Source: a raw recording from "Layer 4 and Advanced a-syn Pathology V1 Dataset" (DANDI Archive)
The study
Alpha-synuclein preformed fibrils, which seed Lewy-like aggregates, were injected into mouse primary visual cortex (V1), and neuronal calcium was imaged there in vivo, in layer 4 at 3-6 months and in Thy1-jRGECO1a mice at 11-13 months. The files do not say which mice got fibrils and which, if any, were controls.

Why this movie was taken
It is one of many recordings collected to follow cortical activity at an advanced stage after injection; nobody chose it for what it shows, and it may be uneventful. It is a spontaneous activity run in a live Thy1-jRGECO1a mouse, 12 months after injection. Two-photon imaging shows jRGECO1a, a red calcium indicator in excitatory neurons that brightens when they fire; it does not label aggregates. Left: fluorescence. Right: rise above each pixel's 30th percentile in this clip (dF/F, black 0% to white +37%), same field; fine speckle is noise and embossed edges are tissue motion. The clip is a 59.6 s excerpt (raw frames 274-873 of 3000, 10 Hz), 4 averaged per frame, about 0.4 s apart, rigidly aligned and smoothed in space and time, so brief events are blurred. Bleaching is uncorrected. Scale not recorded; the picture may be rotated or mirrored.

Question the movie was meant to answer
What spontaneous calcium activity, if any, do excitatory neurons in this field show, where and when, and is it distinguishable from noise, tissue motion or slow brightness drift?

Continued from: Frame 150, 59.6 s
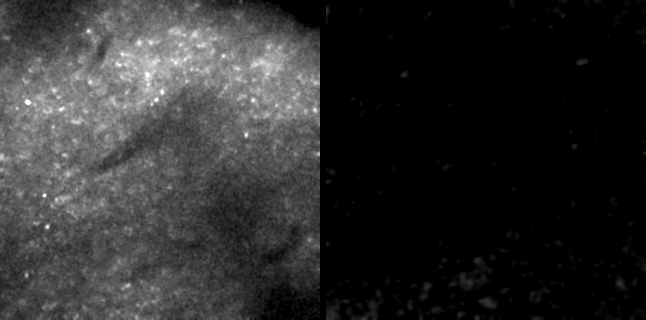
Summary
Excitatory neurons in V1 spike when recurrent and thalamic input depolarises them. Calcium then enters and jRGECO1a brightens, until buffering and extrusion dim it again. Here most neurons were quiet at any moment, and firing passed among small, changing sets of cells. A scattered group rose together at 0.4-0.8 s and cleared by 1.6 s. Single cells then fired in turn, and a vessel-side neuron fired at 4.0-5.2 s during the broadest field-wide gain. After a lull, two upper-right neurons fired strongly at 11.2-12.4 s, and a lower-edge cell followed at 14.4-14.8 s. Scattered groups formed at 16-20 s and 24.8 s, separated by a trough near 22.4 s. Activity was then mostly sparse, with a group at 33.2 s, a strong single-cell burst at 40.8 s, and the same two upper-right neurons together again at 45.6 s. The largest staggered recruitment ran from 50.4 to 52.8 s. A left-side neuron fired at 54.4 s, a weak upper-field group at 55.6-56.0 s, and no strong soma remained at 59.6 s.

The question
The movie answers this largely. Sparse somatic calcium transients are clear: soma-sized spots rise within about 0.4-1 s, decay in place, and often brighten in raw fluorescence, whereas equally large local dimmings are almost absent outside the moving stretch at 51-52 s. The best examples are at 4.0-5.6, 11.2-14.0, 14.4-15.2, 33.2, 40.8, 45.6 and 51.2-52.8 s. They occur across much of the field, mainly left, around the oblique vessel, upper right and at the lower edge. Weak single-frame spots remain uncertain. Slow drift is real but separate: the field dims by about 10%, so early frames look more active and late ones quieter than they were. Diffuse gains are partly resolved. More cells are active when the field is brighter (r = 0.5, above every time-shifted control), which favours shared neuropil activity, but the gains at 42.0, 47.2 and 51-53 s carry motion signs. Spike counts, firing order and any fibril effect cannot be determined.

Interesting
1. Some neurons are recruited repeatedly, and some together. One left-side cell fires near 2.4, 4.8, 16.0, 33.2, 38.4, 41, 51 and 54.4 s. Two upper-right cells and a third below them are co-active at 11.2 s and again at 45.6 s, and across the field events coincide more than chance predicts. I am confident of the recurrence and the clustering in time, but only moderately of a fixed ensemble, which rests on few events in one minute. Motion-corrected cell traces from the full session, tested against time-shuffled data, would help.

2. Strong somatic firing can occur in neuropil troughs (22.4-23.6 and 54.4 s), and neuropil can brighten without strong somata (43.2 s), yet overall the two rise together. Shared input and local spiking may both contribute; in other mice V1 neuropil signals are coherent over at least 200 µm (PMC5519560). Confidence is moderate, because the link was weak in two other sessions and shifts in depth are not measured. A calcium-independent reference fluorophore, with locomotion and pupil recording, would separate motion from brain state.

3. Compact bright puncta persist in raw fluorescence without matching transients. They could be indicator in lysosomes, where jRGECO1a is known to accumulate (PMC4846379), or lipofuscin, and their relation to pathology is unknown. I am confident that they do not flash with firing, but not of their identity; they dim slowly with the rest of the field. Emission spectra, unlabelled age-matched mice, and histology for LAMP1 and phosphorylated alpha-synuclein could test this.

